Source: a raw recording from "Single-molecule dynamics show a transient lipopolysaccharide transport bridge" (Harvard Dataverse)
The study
The authors follow single dye-labelled subunits (LptA, B, C, D or E) of the machinery that carries LPS from the inner to the outer membrane, in bacteria inferred to be live Escherichia coli. Recordings at 0.1 s per frame are for tracking; slower ones are for spot lifetimes.

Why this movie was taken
It is one of many tracking recordings comparing cells with and without arabinose induction of extra wild-type LptC; this one is induced, according to its file name (concentration unknown). Grey spots are labelled LptC, the inner-membrane-anchored subunit (tag and dye unknown). TIRF lights only the cell side next to the coverslip; cell outlines are not shown. 150 frames, 0.10 s apart, 0 to 15.2 s: the start of a 51 s recording. Crop 30.7 µm wide, 0.080 µm per pixel after 2x enlargement. Lightly smoothed, static background subtracted, fixed contrast (brightest objects saturate), no bleach or drift correction. No stimulus during the movie. Spots may vanish by bleaching, blinking or leaving the lit zone; some may be dye stuck to the glass. Brightness and spot counts are not comparable between movies.

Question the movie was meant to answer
How do individual labelled LptC molecules move when extra wild-type LptC is induced, compared with uninduced cells?

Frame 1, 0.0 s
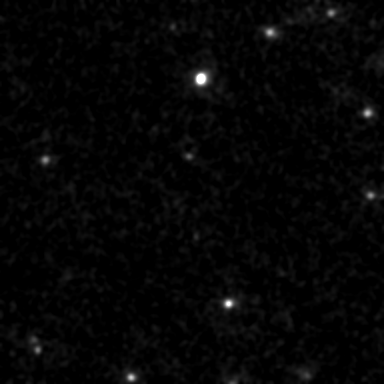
The Lpt machine carries newly made LPS from the inner membrane to the outer membrane, which needs it as a permeability barrier. From other work, the ABC transporter LptB2FG uses ATP to pull LPS out of the inner membrane. It passes LPS to the periplasmic domain of LptC, then along LptA to the LptDE translocon in the outer membrane. LptC is held in the inner membrane by a single helix, which can pack against LptFG. An LptC molecule built into a complete bridge should therefore move little, because it is tied to the nearly immobile outer membrane, while a free one should diffuse quickly. Extra wild-type LptC may compete for places on LptB2FG and leave more labelled copies unbridged; tracking tests that idea.

At the start, labelled LptC is sparse enough to follow singly: about a dozen separate spots, including two less than 1 µm apart that could share a cell. Most are compact, as expected for molecules moving little during the exposure, while a hazier one near the lower edge may be moving or out of focus. The one saturating spot probably holds several dyes, either clustered LptC or dye on the glass. A single frame cannot yet separate bridged from free LptC.

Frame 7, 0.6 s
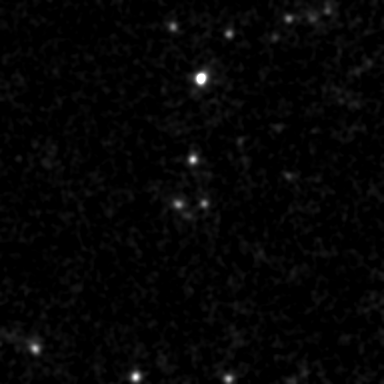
Many labelled LptC molecules are wandering only a few tenths of a micrometre while bright, although the signal itself turns over fast. The molecule at the lower centre shifts about 0.4 µm over 0.2 s, dims, and is nearly lost by 0.3 s. One near the lower edge moves about 0.3 µm over the whole 0.6 s. Two near the centre emerge about 2 µm apart: one hardly moves, while the other drifts about 0.3 µm over 0.3 s. That spread may reflect different degrees of tethering, but free diffusion in the inner membrane can produce similar steps, so these short tracks cannot assign bridged or free states.

Several first-frame molecules disappear within one or a few exposures. Bleaching, blinking, or diffusion around the curved cell out of the TIRF zone could each explain this, so it does not show bridges breaking. The lower-left pair now appears as one brighter spot; whether two molecules met or one went dark is unclear. The saturating spot stays put, consistent with glass-bound dye or an anchored cluster.

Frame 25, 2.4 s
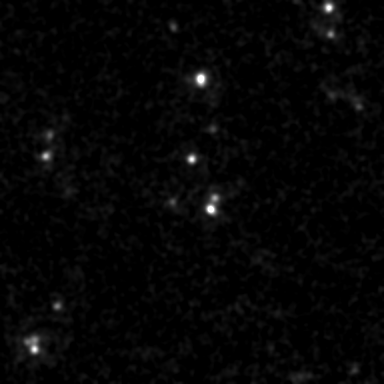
Labelled LptC now shows both slow and quickly replaced molecules. The central molecule stays within about 0.4 µm for 1.8 s. A model single-helix protein diffuses in this membrane at 0.2–0.4 µm²/s (PMC4276291); seen through the thin lit strip of a curved cell, that would typically give about 0.7 µm, and few free molecules would stay lit so long. That leans toward tethering in a bridge or another slow complex, although it dims at 1.8 s and a second molecule could have replaced it.

Elsewhere, signal comes and goes in the same small patches. Two molecules less than 1 µm apart end the interval about 4 µm below the central one, two more light up near the left edge, and both lower-edge molecules are gone by 2.1 s. Renewed signal means bleaching alone cannot explain the turnover: LptC is probably diffusing in from unlit parts of the cell, or its dye is recovering from dark states.

The saturating spot loses at least a quarter of its light in a single exposure at 2.4 s without moving, as expected if one or more of several clustered dyes went dark. The lower-left spot resolves into two by 1.2 s, appears nearly single, then splits again, so the earlier apparent merger need not mean binding. Without the uninduced cells, none of this can be attributed to extra LptC.

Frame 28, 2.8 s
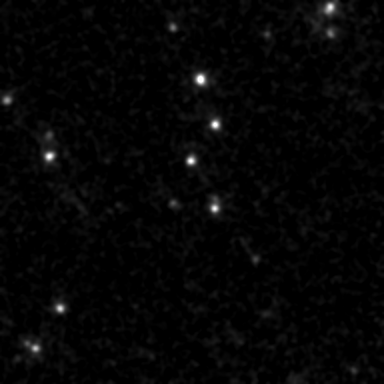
Most labelled LptC in view takes only short steps, but 0.3 s is too short to say how much of it is held. A molecule above the central one, only faint at first, is bright by 2.6 s and then stays within about 0.1 µm for 0.2 s. A freely diffusing single-helix protein would typically show about 0.3 µm in that time, seen in the lit strip of a curved cell. It may have docked in a slow complex, perhaps a bridge, or recovered from a dark state already bound. The central molecule shifts less than 0.2 µm.

Others creep further, about 0.2–0.3 µm each: the brighter of the close pair below, the lower of the left-hand pair and the single molecule toward the lower left. Free diffusion would give about 0.4 µm, so these could be loosely held, riding on a larger mobile complex, or simply free molecules taking ordinary steps.

Hazy signal at the right fades by 2.8 s, as fast or out-of-focus LptC would. Such molecules blur and drop out, so the visible tracks over-represent the slow ones.

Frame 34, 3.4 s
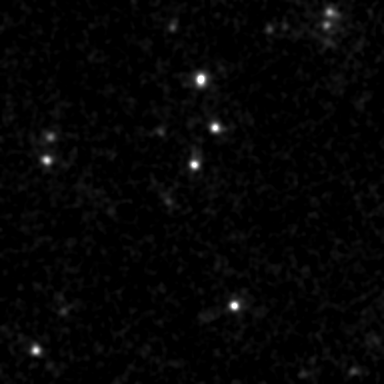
Labelled LptC shows its first clearly mobile pair here. At the upper right, two molecules about 2 µm apart at 2.8 s, probably in one cell, close to about 1 µm by 3.4 s; the lower one travels about 0.7 µm, as a free inner-membrane protein could. The central molecule shifts about 0.4 µm, mostly after 3.1 s, the lower of the left-hand pair moves a similar distance, and the one above centre about 0.3 µm. The saturating spot does not move, so stage drift cannot explain these shifts. Free diffusion seen through the lit strip would typically give 0.4–0.6 µm in 0.6 s, so the central molecule need not be held, which weakens the case for a bridge. A partly assembled LptB2FG–LptC complex, moving slowly, would also fit.

Both members of the close pair below centre vanish within one exposure. Leaving the lit zone or blinking could do this; near-simultaneous bleaching is less likely. At the lower centre, a molecule appears at 3.3 s, brightens and shifts only about 0.1 µm by 3.4 s. The faint signal 0.1 s earlier lay over 2 µm away, too far for the same LptC to have diffused. The lower-left signal dims and then rebrightens in place, favouring blinking or replacement over permanent bleaching.

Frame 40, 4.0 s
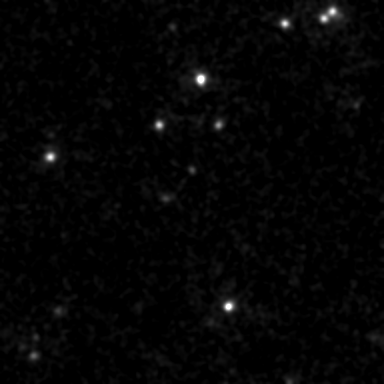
Labelled LptC is moving much as a free inner-membrane protein would: the five molecules followed throughout (central, above centre, left, lower left and lower centre) each shift about 0.4 to 0.5 µm in 0.6 s, while the saturating spot stays fixed. The lower of the upper-right pair moves a further 0.6 µm, ending under 1 µm from its partner. A single-helix protein diffusing at 0.2–0.4 µm²/s (PMC4276291), seen only in the lit strip of a curved cell, would typically show 0.4–0.6 µm. LptC on mobile LptB2FG, or switching between bound and free, fits too. A firm bridge fits less well, though not impossibly: OmpA shows no diffusion beyond about 0.1 µm (PMC3637615), but FepA roams a patch of 0.18 µm radius (PMC5147803). The molecule above centre keeps moving, so a lasting dock there looks weak.

The central molecule fades over several exposures rather than in one step, while another to its upper left brightens just as gradually. Single-dye bleaching is abrupt, so LptC is probably passing along the curved cell through the depth-graded TIRF light, though rapid blinking could look similar. Toward the lower left, a molecule that had dimmed at 3.4 s rebrightens at 3.5 s and drops again at 4.0 s, shifting only about 0.2 µm, as a blinking dye would.

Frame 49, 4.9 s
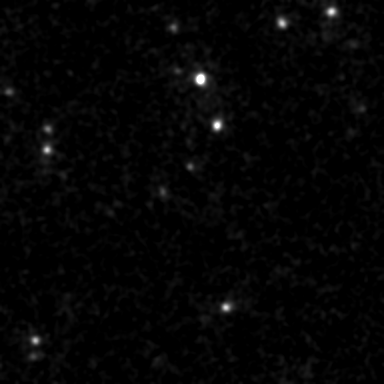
Several labelled LptC molecules creep little while others move on, so mobility differs between molecules and perhaps changes within one. The molecule above centre first jumps about 0.3 µm by 4.2 s as it brightens, then stays within about 0.2 µm from 4.3 to 4.9 s, where free diffusion seen in the lit strip would typically give about 0.5 µm. Transient docking is therefore possible, but a free molecule that happened to take short steps, or a second molecule taking its place, would look similar.

At the upper right, a molecule nearly vanishes by 4.3 s and returns by 4.6 s within about 0.1 µm. Lower-centre LptC likewise dims at 4.6 s and recovers close by. Blinking of slow molecules fits better than fresh LptC arriving at the same spots. The neighbouring upper-right pair draws close enough by 4.2 s to be barely resolved, then separates, so two LptC molecules in one patch can pass without a lasting association.

The left-hand molecule moves about 0.6 µm, and its re-emerging neighbour shifts roughly 0.5 µm in the same direction. If they share a cell, slight cell movement may contribute, so not all creep need be membrane diffusion.

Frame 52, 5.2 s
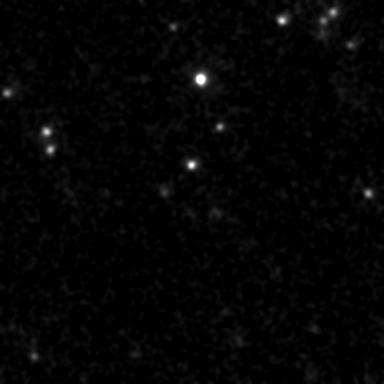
Labelled LptC takes modest steps here, and the main changes are in which dyes emit. Five molecules (above centre, central, the left-hand pair and left edge) each shift only 0.2–0.3 µm in 0.3 s; free diffusion seen in the lit strip would give about 0.4 µm, so the difference is too small to call them held. The molecule above centre drops abruptly to a lower level at 5.1 s and holds it, moving about 0.2 µm. One of two nearby labelled molecules may have gone dark, which would weaken the docking considered at 4.9 s. The central molecule brightens just as abruptly, within about 0.2 µm.

Lower-centre LptC instead fades over three exposures, about 1.8 s after appearing, while LptC near the right edge brightens almost in place. Changing depth or blinking within exposures could explain both. At the upper right, a compact molecule emerges beside persistent haze, perhaps fast LptC slowing.

The left-hand pair now moves in different directions, so whole-cell movement does not explain these steps.

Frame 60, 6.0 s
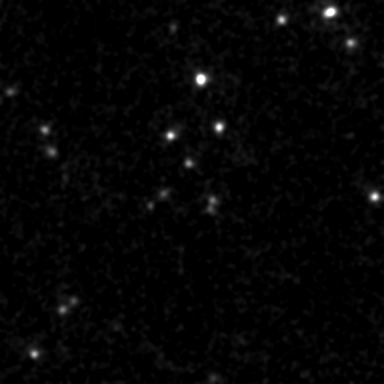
Labelled LptC molecules can approach closely in the membrane while others stay put. At the upper right, two molecules about 1 µm apart close to roughly 0.6 µm by 5.5 s, then become unresolved and brighter together from 5.6 to 6.0 s. Neither dye needs to have gone dark, so they probably share a cell and came within about 0.3 µm. That is far larger than a protein, so it does not show LptC pairing or joining one machine.

The molecule above centre stays within about 0.15 µm for 0.8 s, nearly goes dark at 5.8 s and is bright again at 6.0 s in the same place, which restores support for a docked LptC with a blinking dye. A molecule emerging to its left instead creeps about 0.5 µm from 5.3 s, most of it by 5.7 s, and right-edge LptC also travels about 0.5 µm.

The left-hand pair fades and returns nearly in place while other molecules stay bright: the lower member is lost by 5.4 s, the upper only dims. Their cell may have briefly lifted in the TIRF field, or both dyes blinked.

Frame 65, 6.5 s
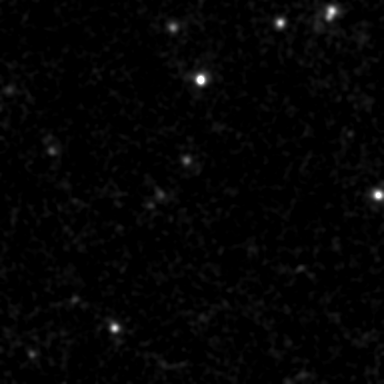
Labelled LptC's visible tracks are now ending without the molecules speeding up, so dye loss or depth change, rather than release from a complex, may be setting when they end. The molecule above centre fades progressively from 6.0 s and is lost by 6.5 s, moving no more than about 0.3 µm. Its left neighbour is equally confined but disappears in one exposure after 6.3 s. The abrupt loss fits bleaching or blinking. The gradual fade could be LptC moving deeper into the cell's unlit side, rapid blinking, or several overlapping dyes going dark in turn. Neither shows a bridge breaking.

At the upper right, the merged signal changes its long axis and is nearly resolved into two at 6.5 s. Proximity without stable pairing explains that well.

LptC at the lower left brightens almost in place by 6.5 s, so slow molecules also keep appearing. The upper member of the left-hand pair disappears at 6.1 s while its partner persists, which makes independent blinking more likely than the cell lifting I suggested at 6.0 s.

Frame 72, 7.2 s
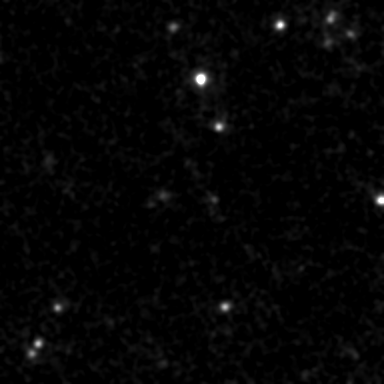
Most labelled LptC remains slow, and new visible molecules mainly light up in place. At the lower centre and toward the lower left, molecules emerge by 7.0 s and shift only about 0.2 µm or less over 0.2 s. Signal also returns above centre, probably where LptC faded before 6.5 s. That favours a blinking, confined molecule over one that left, though a replacement is possible.

Near the lower-left corner, LptC appearing at 6.9 s moves about 0.5 µm in 0.3 s, about what free diffusion predicts. It ends roughly 1 µm from a nearly stationary neighbour. If they share a cell, this suggests two mobility states, but one short track cannot prove it.

The merged upper-right signal dims by 6.7 s, so one dye may have gone dark. Two more molecules then appear about 2 µm away by 7.1 and 7.2 s. The first is too far to be the lost partner diffusing away within one exposure, so this is not a complex visibly separating.

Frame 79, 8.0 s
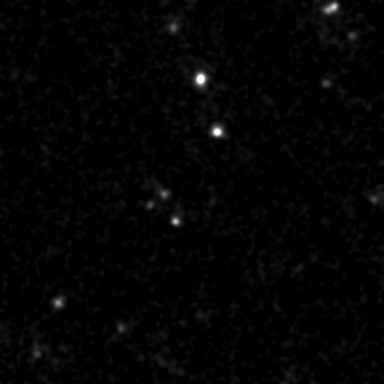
Labelled LptC again shows a range of behaviours, most clearly at the upper right. There, one molecule creeps only about 0.3 µm in 0.8 s, somewhat less than free diffusion would typically show. Signal initially about 2 µm away is displaced about 1.3 µm by 7.8 s. The two may share a cell, but the moving signal splits into two at 7.5 s and again at 8.0 s, so two dyes alternating could mimic one travelling LptC. A third molecule nearby, fixed within about 0.15 µm up to 7.8 s, shifts about 0.25 µm as it dims and is gone by 8.0 s.

Other slow molecules also end differently. Lower-centre LptC disappears within one exposure at 7.5 s, as bleaching or blinking would produce. Right-edge LptC fades from 7.8 s while shifting about 0.3 µm, which fits movement around the curved membrane.

The molecule above centre dims at 7.3–7.5 s, then is bright by 7.8 s almost in place, supporting blinking over escape, before creeping about 0.3 µm by 8.0 s. Firm anchoring through a bridge therefore remains doubtful for this one. Near the centre, a new signal lights up already in place at 7.9–8.0 s, with nothing seen approaching.

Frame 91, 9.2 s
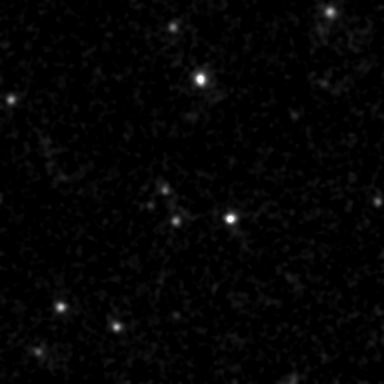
Labelled LptC mostly behaves as held molecules whose dyes switch off and on, so blinking explains much of the turnover. Right-edge LptC brightens at 8.4 s, fades by 8.6 s and is bright again at 9.0 s, all within about 0.3 µm; this corrects my 8.0 s reading of its fading as movement around the cell. Lower-left LptC is dark or very faint from 8.1 to 8.8 s, then returns about 0.4 µm away, although replacement is possible after that gap.

The lowest of three molecules near the centre stays within about 0.1 µm for 1.2 s, where free diffusion seen in the lit strip would typically give over 0.5 µm. LptC in a complete bridge could be this still, but so could dye on glass. Its neighbour about 2.5 µm away creeps roughly 0.3 µm.

The molecule above centre is confined until 8.7 s and gone by 8.8 s, with a single dimmer exposure in between, as when a dye bleaches or blinks off partway through an exposure. Bright LptC appears at 9.2 s about 7 µm away, too far to be the same molecule.

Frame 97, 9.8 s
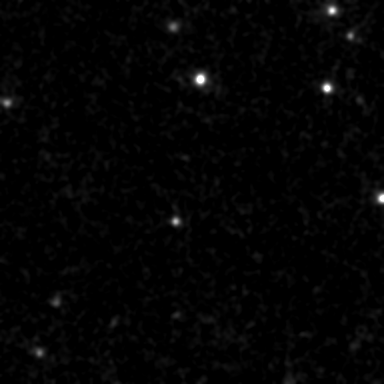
Labelled LptC keeps splitting into still and creeping molecules, and signal appears and ends within both groups. The lowest molecule near the centre has now moved less than about 0.1 µm for 1.8 s. It could be LptC in a bridge, or dye on glass. Its upper neighbour is just as still until 9.5 s, then vanishes in one exposure. The bright LptC to the right dims at 9.3 s and is gone by 9.4 s without shifting, perhaps because the dye went dark partway through an exposure. Neither ending shows release.

At the upper right, haze sharpens almost in place into compact LptC at 9.5 s, which brightens through 9.8 s while creeping about 0.4 µm. LptC moving nearer the glass, or a second dye switching on, would fit. Right-edge LptC instead brightens abruptly at 9.4 s.

Toward the lower left, one molecule fades progressively as it moves about 0.6 µm, plausibly around the curved cell. A nearby one dims, recovers and nearly disappears, more like blinking.

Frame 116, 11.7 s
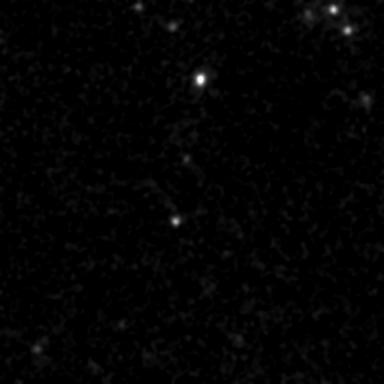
Labelled LptC separates more clearly into fixed and wandering molecules as the tracks lengthen. The lowest molecule near the centre has stayed within about 0.1 µm for 3.7 s at fairly steady brightness, where a free molecule would roam a micrometre or so or leave the lit strip. That is as still as a complete bridge should be, but in outlined recordings of the same system the stillest emitters mostly lie off the cells, so dye on glass is the likelier reading. Signal above the saturating spot, in the same place since the start, brightens by 10.1 s and drops back by 10.7 s, probably a dye blinking.

The upper of two lower-left molecules instead wanders: from a blurred start at 9.8 s it moves about 0.8 µm by 10.7 s, then comes most of the way back by 11.4 s. Free diffusion within one small cell would do this, as would a mobile inner-membrane complex; a firm bridge would not. It is lost by 11.6 s, as its partner fades.

The upper-right pair also wanders, each member over 0.6–0.8 µm, before ending near its old place, and a third signal appears briefly beside it. The bright molecule below that pair moves only about 0.3 µm before vanishing by 10.4 s, so no release is visible. Right-edge LptC is lost at 10.0 s at the very border and may simply have left the field.

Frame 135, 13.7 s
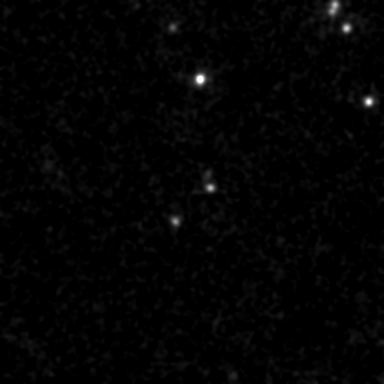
Labelled LptC still divides into fixed and wandering molecules. The lowest near the centre has stayed within about 0.1 µm for 5.7 s, compatible with a bridge but just as well with glass-bound dye. Above and to its right, LptC appears bright at 12.8 s, shifts about 0.3 µm, then flickers nearly in place: dim at 13.1–13.2 s, back at 13.3 s, almost lost at 13.5 s and back again at 13.6 s. Blinking of a slow molecule explains that best.

At the upper right, the lower molecule strays 0.6–0.7 µm by 13.4 s and then mostly returns, which is too mobile for a firm bridge. Its neighbour brightens sharply at 12.3 s and then resolves into two signals about 0.6 µm apart, so a second LptC was probably close by.

Lower-left signal lies 0.9 µm away at 12.0 s and is back by 12.3 s, but both positions are lit at once at 11.9 and 12.1–12.2 s, so two dyes alternating explains this better than one fast excursion. Near the right edge, but about 8 µm from the molecule lost at 10.0 s and so a different one, faint LptC creeps about 0.6 µm, then brightens over 13.5–13.6 s.

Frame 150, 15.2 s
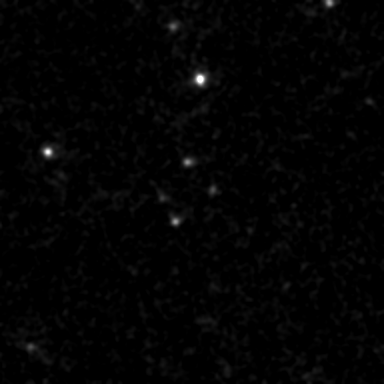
Labelled LptC ends this excerpt as it began, with still and mobile molecules side by side, although fewer are lit at once, as bleaching would produce. The contrast is clearest among molecules that light up late. The one in the central patch shifts no more than about 0.25 µm from 14.7 to 15.2 s, and another beside the saturating spot stays within about 0.1 µm from 14.3 to 15.0 s, as if already held in a complex or stuck to glass. The one near the left edge moves about 0.8 µm as it brightens from 14.6 s, which is compatible with free LptC diffusing toward the glass.

The lowest central molecule has not moved in 7.2 s; a bridge remains possible, but glass-bound dye is likelier. Its neighbour to the right drops out at 14.3–14.4 s, returns in place, is lost again at 14.8 s and returns faintly within 0.3 µm, probably blinking.

The second right-edge molecule fades over about 0.4 s and is gone by 14.2 s, with faint signal in the same place at 15.2 s, so its dye may be blinking. At the upper right, the lower molecule is dark at 14.2 s while two faint signals appear over 1 µm away on either side; it is back near its old place by 14.5 s. Separate dyes lighting up fit this better than one excursion.

No mobility trend is evident over 15 s, and any effect of extra LptC still needs the uninduced tracks.

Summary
LptC receives LPS from the inner-membrane transporter LptB2FG and passes it along LptA to the outer membrane. Bridged LptC should be nearly immobile, since outer-membrane proteins stay within about 0.1–0.2 µm (PMC3637615, PMC5147803); a free single-helix protein diffuses at 0.2–0.4 µm²/s (PMC4276291).

Here, labelled LptC showed a range of mobility throughout, with no clear trend over 15 s. Molecules tracked for at least 0.5 s, the fixed ones aside, moved on average about 0.23 µm in 0.3 s and 0.32 µm in 0.6 s. That is less than free diffusion should give in the lit strip of a curved cell (roughly 0.4 and 0.5 µm), though long tracks favour slow molecules. Some stretches did match it: five molecules moved 0.4–0.5 µm in 0.6 s (3.4–4.0 s), an upper-right molecule about 1.3 µm between 2.8 and 4.0 s, and a lower-left one about 0.8 µm out and most of the way back (9.8–11.4 s). One near the centre stayed within about 0.1 µm from 8.0 to 15.2 s, but such fixed emitters are probably dye on glass. Two upper-right molecules closed to within about 0.3 µm at 5.6–6.0 s and were nearly resolved again by 6.5 s, without evidence of binding. Signals often vanished and returned almost in place, so blinking probably explains much of the turnover, while bleaching left fewer lit by the end. No bridge visibly assembled or broke.

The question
The movie answers it partly: it describes the induced condition but cannot by itself show an effect of extra wild-type LptC. In induced cells, visible labelled LptC is mostly slow, with some stretches of free-like motion. If extra LptC displaces labelled copies from LptB2FG, the mobile share should exceed that in uninduced cells. The same simple tracking in two uninduced recordings gave average moves of about 0.27 and 0.32 µm in 0.3 s, against 0.23–0.30 µm in four induced ones, so no rise in mobility is apparent. That comparison is coarse: spot density and recording dates differ, and fast molecules blur and drop out. Without cell outlines, glass-bound dye cannot be excluded here; in outlined recordings the stillest emitters lie mostly off the cells. Many tracks from both conditions, restricted to cells, with bound fractions and diffusion coefficients, are needed.

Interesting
1. Some LptC wanders and then returns, as at the lower left (9.8–11.4 s) and upper right (12.3–13.7 s). It may be free LptC in a small lit patch or LptC riding on unbridged LptB2FG; cell movement may contribute. Confidence: low to moderate. Test: track LptC and labelled LptB or LptF in two colours, with and without LptA depletion, and with cell outlines.

2. Signal recurs in the same patches, including the centre, left and lower left, at 0.0, 3.4, 6.0 and 15.2 s. The recurrence is clear, but its cause is not: these may simply be cell positions, blinking dyes or favoured assembly sites. Test: add cell outlines, measure blinking in fixed cells, and compare the recurrence with simulated random positions.

3. One LptC above centre moved about 0.3 µm at 4.0–4.2 s, stayed within about 0.2 µm from 4.3 to 4.9 s, and then within about 0.15 µm from 5.2 to 6.0 s while its brightness switched. It may have docked transiently, or a second molecule may have replaced it. Confidence: low. Test: use a non-blinking dye, fit state-switching models to long tracks, and see whether an LptC mutant that cannot bind LptFG loses the pauses.

